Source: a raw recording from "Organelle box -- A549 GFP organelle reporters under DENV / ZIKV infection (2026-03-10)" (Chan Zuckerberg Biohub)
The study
Live human lung adenocarcinoma cells (A549), each well carrying one GFP-tagged organelle marker, were imaged in 3D every 6 h on a spinning-disk confocal. There were two uninfected wells, one Dengue-virus well and one Zika-virus well. The archive gives no virus dose and says only that filming began a few hours after virus was added to the infected wells.

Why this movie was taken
It is one uninfected control field (well B2), for comparison with infected fields carrying the same marker. It was not chosen for what it shows and may be uneventful. Left: GFP-tagged H2BC21, a chromatin marker, as a maximum projection that may not span the cells' whole depth; gamma 0.7, fixed contrast, brightest parts can saturate. Right: label-free phase of the same field, one plane, reconstructed from brightfield. Only 4 frames, at 0, 6, 12 and 18 h after the first; cells can move, divide or detach unseen between them. 0.353 µm per pixel. No correction for bleaching, drift or focus was added. Fields of one well may overlap and are not independent replicates.

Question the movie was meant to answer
Without virus, what do the chromatin signal, the nuclei and the cells' shape, number and position look like at each time point, and what, if anything, changes over 18 h?

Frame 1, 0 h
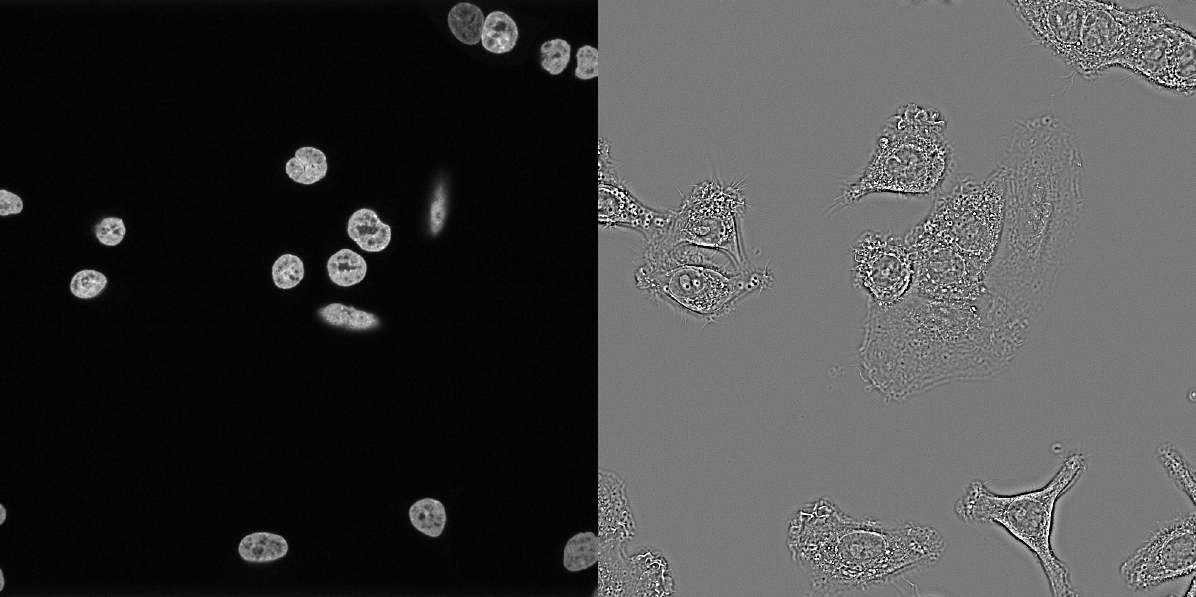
H2BC21 is a form of histone H2B, a core protein of the nucleosome, so its GFP tag shows where DNA is packed. In a cycling A549 cell this chromatin stays spread through the nucleus in interphase, then condenses into chromosomes at mitosis and is shared between two daughters. With no virus here, the film asks how much nuclei, cell number and shape vary by themselves over 18 h.

At this moment the visible cells are in interphase: about 18 nuclei, some cut by the field edge, have smooth borders and finely textured chromatin, with no metaphase plate or separating chromosome sets. The dark gaps inside them are most likely nucleoli, where ribosomes are assembled and chromatin is sparse; phase shows matching dense bodies in some cells. Several nuclei are notched or lobed, a common feature of cancer lines. One nucleus is clearly dimmer than its neighbour, probably from unequal tag expression, though depth could contribute.

The cells are sparse and well attached. A central island combines compact, granular cells with two broadly flattened ones, while others are solitary, including one stretched into three arms. The flattened cells' elongated nuclei look blurred, probably because they are partly outside the imaged depth, so their texture says little about chromatin.

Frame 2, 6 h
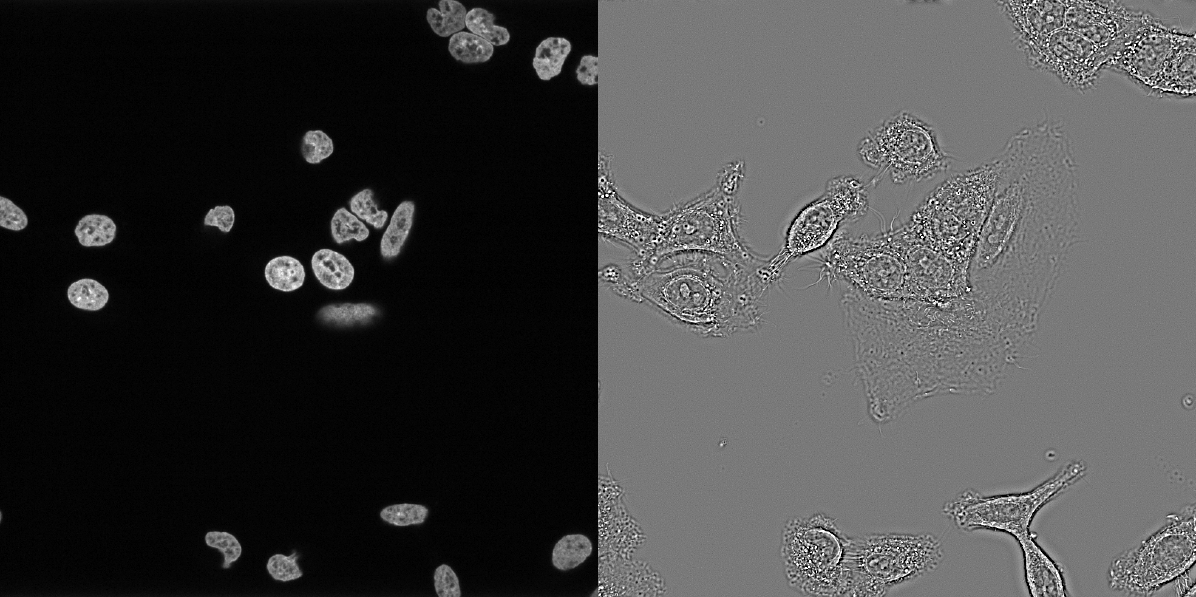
The population is proliferating: about 18 nuclei have become 22, although one left at the edge. Most of the gain fits mitoses completed between frames, and no condensed chromosomes were caught: in A549 cells carrying H2B-GFP, mitosis takes only about 30 min from first condensation to anaphase [PMC3180452]. The large lobed nucleus of the solitary cell above the island is replaced by two smaller ones in separate cells. The three-armed cell and the spread cell beside it are also each now a pair. Several new nuclei are small and indented, as expected soon after chromatin decondenses in early G1.

Within the island, the notched nucleus has given way to two apposed ones; division is likeliest, but binucleation is possible because no boundary is clear between them. Among the crowded cells at the upper edge, two dimmer nuclei take the place of the bright one, together carrying about 1.3 times its H2BC21 signal, while its dim neighbour keeps its signal. This also fits division, the tagged histone being shared between daughters, better than an arrival across the edge.

Elsewhere, a small nucleus in the left-hand group has enlarged from about 100 to 150 µm², probably by interphase growth or flattening. One flattened cell's nucleus is now sharp, with nucleolus-like gaps, supporting depth as the cause of its earlier blur.

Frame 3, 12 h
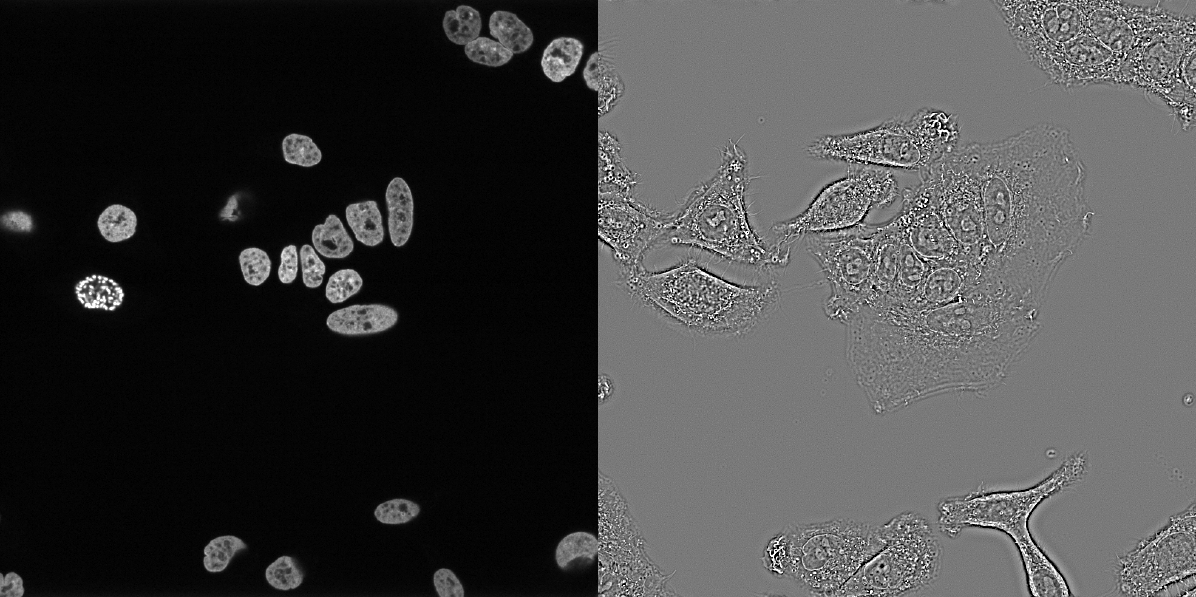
The cells keep cycling, and this frame catches mitosis directly. In the lower cell of the left-hand group, H2BC21 has resolved into many bright, compact bodies inside a still-oval nuclear outline, many at its rim. This is most likely late prophase, when condensing chromosomes often lie along the nuclear envelope. The earlier dense nucleolus is no longer evident, as expected when nucleoli disassemble. The cell remains intact and spread, which argues against apoptotic condensation.

In the island, two large nuclei (about 160 and 185 µm²) have been replaced by four of about 90 to 130 µm², fitting two completed divisions. They account for the net rise from about 22 to 24, since one nucleus entering at the lower left edge is offset by one lost from view. The apposed nuclei from 6 h have each grown by a third or more and become less indented, consistent with G1 growth. They lie only about 1 µm further apart, too little to tell two cells from one binucleate cell.

The second flattened cell's nucleus is now sharp too, further supporting depth as the cause of its blur. Conversely, the slender cell's small nucleus looks ragged and dim, but its body is intact, so it is probably only partly within the imaged depth.

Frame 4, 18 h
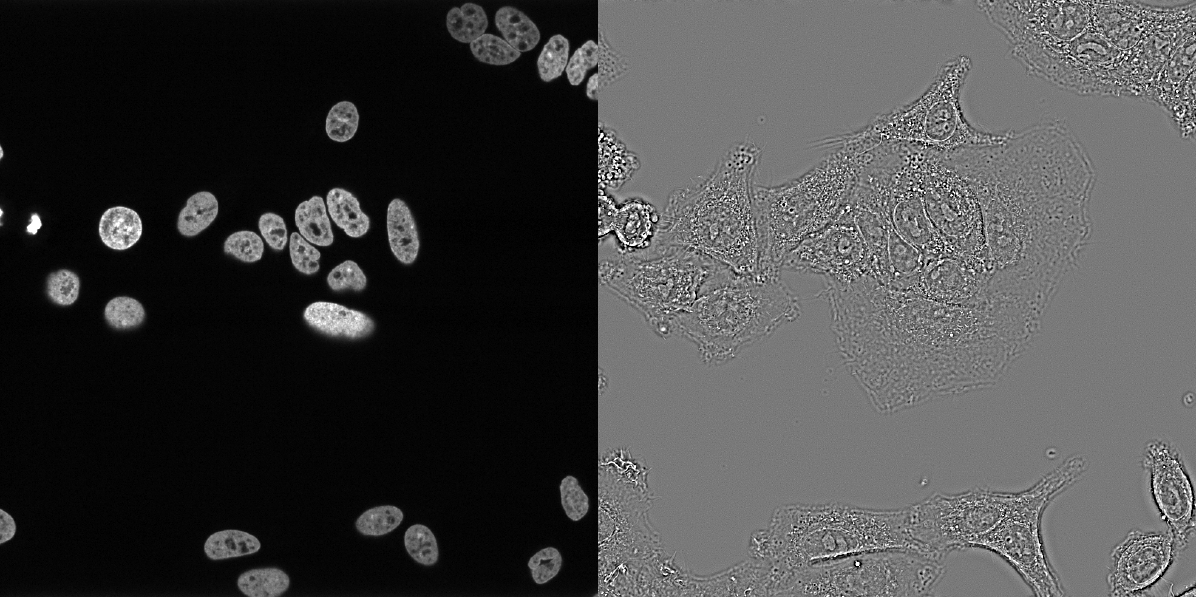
The prophase cell has completed mitosis: two similar interphase nuclei in separate, spread cells replace its condensed chromatin, supporting the earlier staging. At lower right, one large nucleus has given way to two smaller ones in compact cells, probably another division, though an arrival across the edge is possible. At the upper right edge, the largest bright nucleus of the crowded group has likewise probably been replaced by two smaller ones of similar brightness.

At the left edge, a cell that was spread with an interphase nucleus is now two rounded cells joined at a narrow waist. One holds a very bright chromatin bar about 7 by 4 µm lying across the pair's long axis, and the edge cuts through equally bright chromatin in the other. This best fits late mitosis, with two condensed chromosome sets as the cell body cleaves; surface blebs and the cropped partner leave apoptosis possible.

The round nucleus in the left-hand group is larger, brighter and coarser, perhaps nearing mitosis. The lower flattened cell's nucleus is about half again as bright; G2 chromatin content or a depth change could explain it. Other nuclei brightened or dimmed more modestly, arguing against a general illumination shift.

The slender cell's nucleus is now whole, supporting depth as the cause of its ragged look, and its body has flattened against the island. The island's apposed nuclei again lie within 1 µm of each other. Nuclei rise from 24 to about 27, plus two edge slivers: without virus, the population keeps dividing, spreading and making new contacts.

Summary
H2BC21 is packaged into nucleosomes, so its GFP tag follows chromatin as cells grow, condense their chromosomes and divide. At 0 h about 18 interphase nuclei lay in sparse, attached cells. By 6 h there were about 22: the lobed, three-armed and lower spread cells had each probably become two, as had a bright nucleus at the upper edge, and a notched island nucleus had given way to an apposed pair. By 12 h two more island nuclei had been replaced by four smaller ones, and one left-hand cell was in probable late prophase, its chromatin condensed within a still-oval nuclear outline. By 18 h two interphase nuclei had replaced it, lower-right and upper-right cells had probably divided too, and a left-edge cell was probably in late mitosis. About 27 nuclei were then visible, plus two edge slivers. Indented nuclei became smoother, consistent with G1 growth, and cells spread until the solitary groups and central island met. Several apparent changes in texture or brightness probably came from nuclei moving into or out of the imaged depth.

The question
The movie answers it partly. All four frames show mostly smooth interphase nuclei with textured chromatin and nucleolus-like gaps. Nuclei rise from about 18 to 22, 24 and 27, although edge traffic makes these counts a poor growth rate. The 12 and 18 h frames best document division: condensed chromatin, then two nuclei. Cell shapes change from isolated or armed toward broader, touching sheets, with modest movement. No general chromatin change or widespread death is visible; the bright chromatin at the left edge at 18 h is most likely mitotic. Six-hour gaps hide most mitoses, which last about 30 min from condensation to anaphase in A549 cells [PMC3180452], and one field cannot show between-well variation or what virus would change.

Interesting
1. The two flattened island cells keep long, large nuclei and show no division while compact neighbours divide. They could be senescent, polyploid or simply slow; the lower nucleus brightens by about half at 18 h, but depth may contribute. Confidence is moderate that they did not divide, low on cause. Longer filming, EdU, DNA content and p21 staining would separate these.

2. The probable sister nuclei of the lower spread cell are indented at 6 h, with tapering tails, and smoother by 18 h. Nuclear reassembly around the centrosome, pulling by the cytoskeleton or a resolved chromatin bridge could explain this. Confidence is moderate for the shape change, low for mechanism. Minute-scale imaging with lamin and tubulin markers would test it.

3. At the left edge at 18 h, two rounded cells joined at a waist each hold very bright, compact chromatin, one as a bar across the pair's axis. Another uninfected field shows late-mitotic pairs with the same arrangement, so late mitosis is favoured with moderate confidence; surface blebs and the cropped partner keep apoptosis possible. A wider field, faster frames and a caspase reporter would decide.

